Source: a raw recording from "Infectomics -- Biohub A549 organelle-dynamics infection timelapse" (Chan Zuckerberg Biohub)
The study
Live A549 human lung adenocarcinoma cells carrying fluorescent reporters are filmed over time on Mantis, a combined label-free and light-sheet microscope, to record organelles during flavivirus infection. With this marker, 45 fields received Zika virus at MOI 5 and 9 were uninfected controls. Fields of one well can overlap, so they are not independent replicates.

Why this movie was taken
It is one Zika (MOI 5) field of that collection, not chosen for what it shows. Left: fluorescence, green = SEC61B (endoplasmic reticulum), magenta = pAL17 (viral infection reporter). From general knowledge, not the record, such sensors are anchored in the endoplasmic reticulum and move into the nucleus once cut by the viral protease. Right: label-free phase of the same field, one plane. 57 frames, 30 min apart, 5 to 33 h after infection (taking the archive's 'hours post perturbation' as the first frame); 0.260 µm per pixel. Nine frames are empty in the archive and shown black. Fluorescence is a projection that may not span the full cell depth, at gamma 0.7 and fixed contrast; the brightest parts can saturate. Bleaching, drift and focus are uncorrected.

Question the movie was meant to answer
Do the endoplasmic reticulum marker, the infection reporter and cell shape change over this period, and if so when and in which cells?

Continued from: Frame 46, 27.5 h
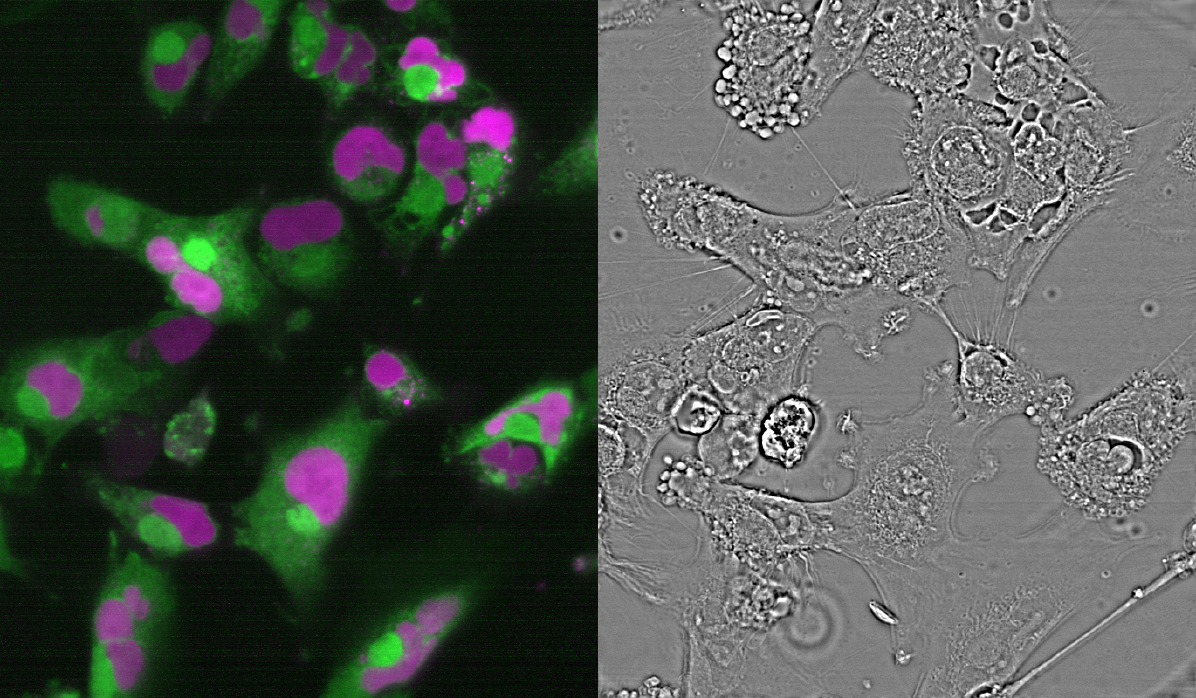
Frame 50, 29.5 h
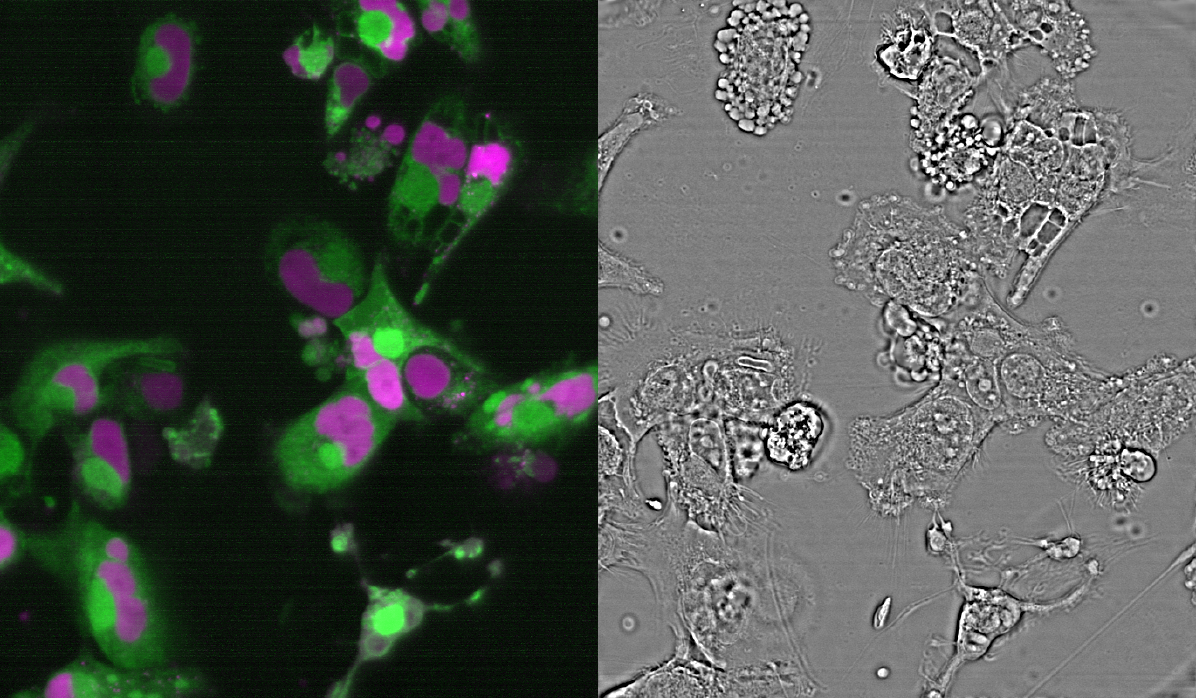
Cell death is accelerating, and it is taking cells that carry ER globules. The cell with the ragged nucleus, at lower right, draws in its ends by 28 h, then collapses by 28.5 h onto thin retraction fibres with bulbous tips. Its nuclear pAL17 is largely lost while the ER globule stays compact, so the envelope has probably failed before this membrane mass comes apart. Above it, the pAL17-rich cell followed since early on, its nucleus notched around ER, shrinks and blebs by 28.5 h, leaving a granular remnant with small pAL17 bodies by 29 h. An upper neighbour and the small lobed right-edge cell also become blebbed remnants. The cell stretched across the upper left still holds two pAL17 compartments at 29 h but is a blebbed body by 29.5 h. Zika cytotoxicity is the likely cause, since uninfected fields are near confluent at this age with only scattered remnants.

A globule does not mean immediate death: the blebbed top-left cell keeps nuclear pAL17 throughout. The pale cell's globule tightens again as its nucleus lobes and the cell contracts, so its apparent loosening was not lasting. Nuclear pAL17 in survivors shows no clear further rise.

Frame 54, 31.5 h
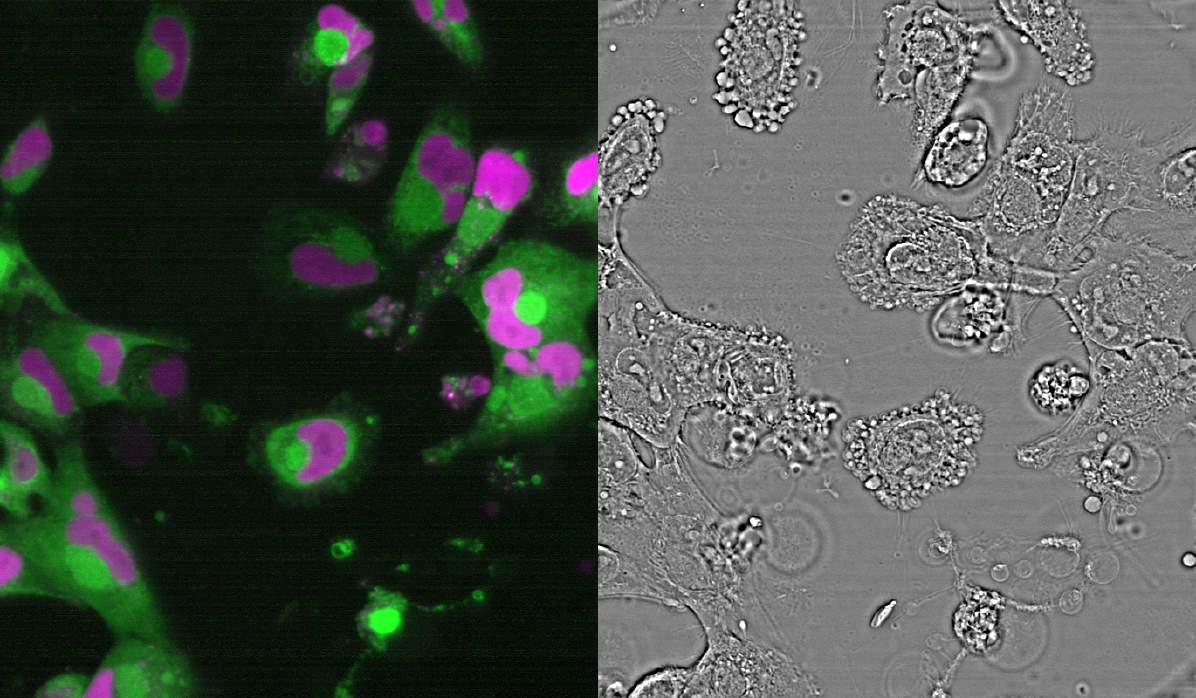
Death continues cell by cell, and globules neither predict it nor depend on the cell surviving. The round-nucleus cell in the central cluster, which has little SEC61B and no obvious globule, still confines pAL17 at 30 h but is a blebbed remnant with scattered reporter droplets by 30.5 h. It is the daughter that received no globule in the 18.5-20 h division; its sister, which kept the globule and the brightest puncta at the upper right, is alive. A neighbour of the dead cell, carrying a bright globule and a bilobed nucleus, moves away and spreads by 31.5 h with reporter confined. In the collapsed lower-right cell, SEC61B stays concentrated in its globule as the body turns granular and sheds large clear bubbles, suggesting a densely packed membrane mass that persists after cell failure.

The pale cell contracts and is covered in blebs by 30.5 h, like the top-left cell, yet both keep nuclear pAL17 through 31.5 h, so blebbing can long precede envelope failure.

Large clear compartments between ER strands in the upper-right pair shrink away by about 31 h; they may be gaps closing or ER-derived vacuoles resolving, which Zika causes in other work (PMC6971992). The puncta-rich sister's nucleus enlarges and dims slightly, giving no sign of further cleavage.

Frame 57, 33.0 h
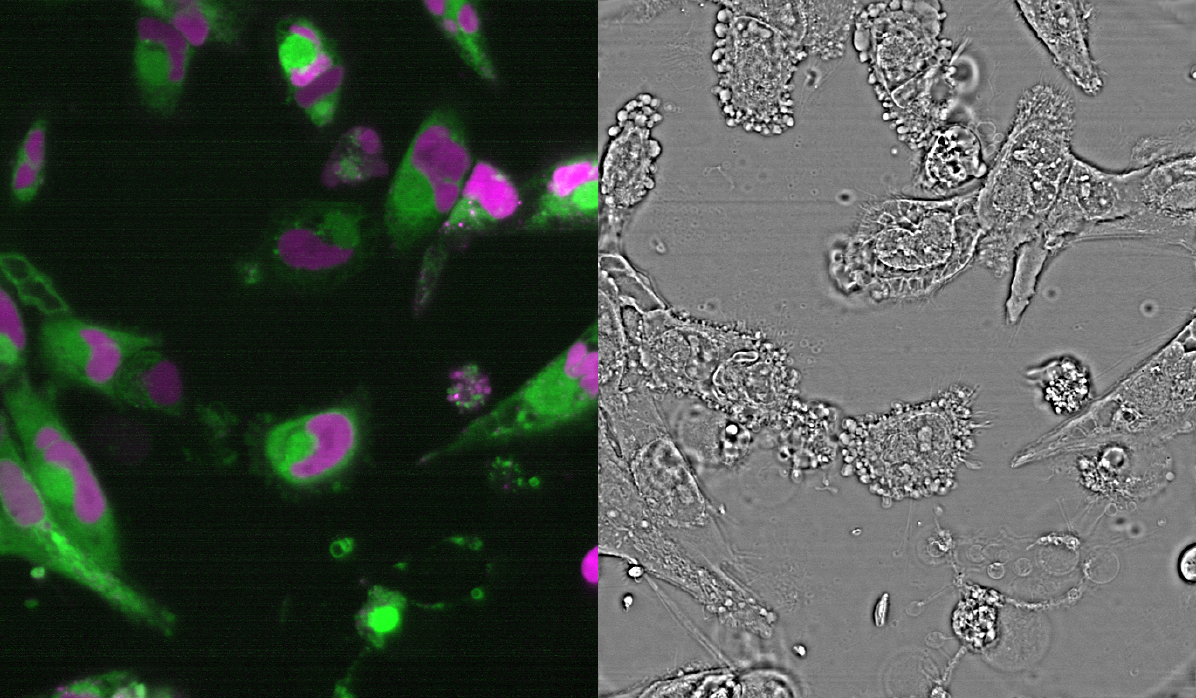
By the end of the recording, death and survival still coexist among cells with perinuclear ER bodies. At the lower left, a spread cell with dense ER and nuclear pAL17 collapses into a granular, blebbed body by 32 h and is gone from that spot by 32.5 h, probably detached. The top-left cell instead loses most of its blebs by 32.5 h and re-forms them by 33 h with reporter confined, so this blebbing is dynamic cortical stress rather than committed death.

The puncta-rich sister at the upper right withdraws ER and puncta from its tail, and its dense ER body becomes smaller and looser by 33 h. At the left edge, SEC61B outlines large clear compartments in a process, perhaps ER-bounded vacuoles. The bilobed cell and its lobed neighbour migrate largely out of view, so their fate is unknown.

Surviving nuclei show no clear further pAL17 rise, and their ER holds little reporter. Uninfected fields at this age are near confluent, with pAL17 still over a reticular ER and no matching globules. That contrast makes Zika the best explanation for the reporter shift, ER condensation and most of the death here, even though individual cells reach each stage at different times.

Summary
A549 cells build a reticular ER continuous with the nuclear envelope, the membrane Zika is known to use for replication. Early on the cells migrated and five divided (5-8.5 h), with envelopes resealing and pAL17 re-entering daughter nuclei within about half an hour. Until 8.5 h pAL17 lay mainly over the ER and in puncta, with a moderate nuclear baseline also present in uninfected fields. From about 9.5 h it moved inward: tracked nuclei roughly doubled or rose more modestly while their ER dimmed, and most became brighter than their ER between 9.5 and 13 h.

From about 13 h, ER packed beside nuclei, passing through ring-like bodies in some cells and forming smooth globules in many by 22-24.5 h. Nuclei bent and lobed around them, probably under the combined push of these bodies and the cytoskeleton. Some reporter-positive cells still divided (15.5-16.5 and 18.5-20 h, probably also 23.5-26 h). Deaths began at 19-20 h, clustered at 22.5-24.5 h and accelerated after 28 h. By 33 h the layer was sparse, with survivors still confining reporter.

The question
Yes, all three change, in a repeatable order. The reporter moves first (about 9.5-14.5 h in most cells, nucleus-to-ER ratio from about 0.5 to 2 or more). The pale central cell lags, crossing at about 18 h before its ER cap closes at 20.5 h. ER condensation follows (13-24.5 h), then blebbing and death (19-33 h). Two uninfected fields from one well kept a ratio near 0.3-0.6, a reticular ER, and grew toward confluence with few deaths; a Zika field in another well repeated the shift and globules. This fits protease activity, then membrane remodelling, then cytotoxicity, and the timing resembles a similar sensor in dengue (onset about 8 h, half-maximum about 14 h; PMC9640912). The SEC61B-rich cell never reported. Nuclear lobing alone is weak evidence, since uninfected cells also show lobed nuclei. Bleaching and projection limit absolute brightness, and viral protein was not stained.

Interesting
1. The SEC61B-rich cell formed a globule (14.5-16.5 h) though it had almost no pAL17 to report with. A comparable SEC61B-strong, pAL17-poor cell in an uninfected field kept a reticular ER and even divided, which argues against overexpression alone, from one cell each. The ring-like stage resembles the Zika compartment built around the centrosome (PMC13517270). Staining for NS3, double-stranded RNA and the centrosome would test it.

2. Loss and return of nuclear pAL17 late in infection is best read as mitosis: two daughters or a connecting bridge were seen at the right edge (15.5-17.5 h) and upper right (18.5-20 h), less clearly at the right edge again (23.5-26 h) and at the top edge (22.5-24 h). At the upper right only one daughter kept the globule; the other died by 30.5 h while its sister survived. One pair cannot show a cause. Chromatin and centrosome markers with faster imaging would test whether globules segregate unequally and matter for fate.

3. Blebbing can reverse or last for hours with pAL17 confined: one globule-bearing cell blebbed at 22 h, recovered, and blebbed again from 27 h. A globule can outlast its collapsed cell (28.5-33 h), yet another dispersed within half an hour as its cell died (24-24.5 h). Cortical stress may therefore precede envelope failure, and globules may be tightly packed membrane of varying stability. Confidence is moderate. Caspase and membrane-permeability dyes, myosin inhibition and photobleaching of SEC61B would test this.

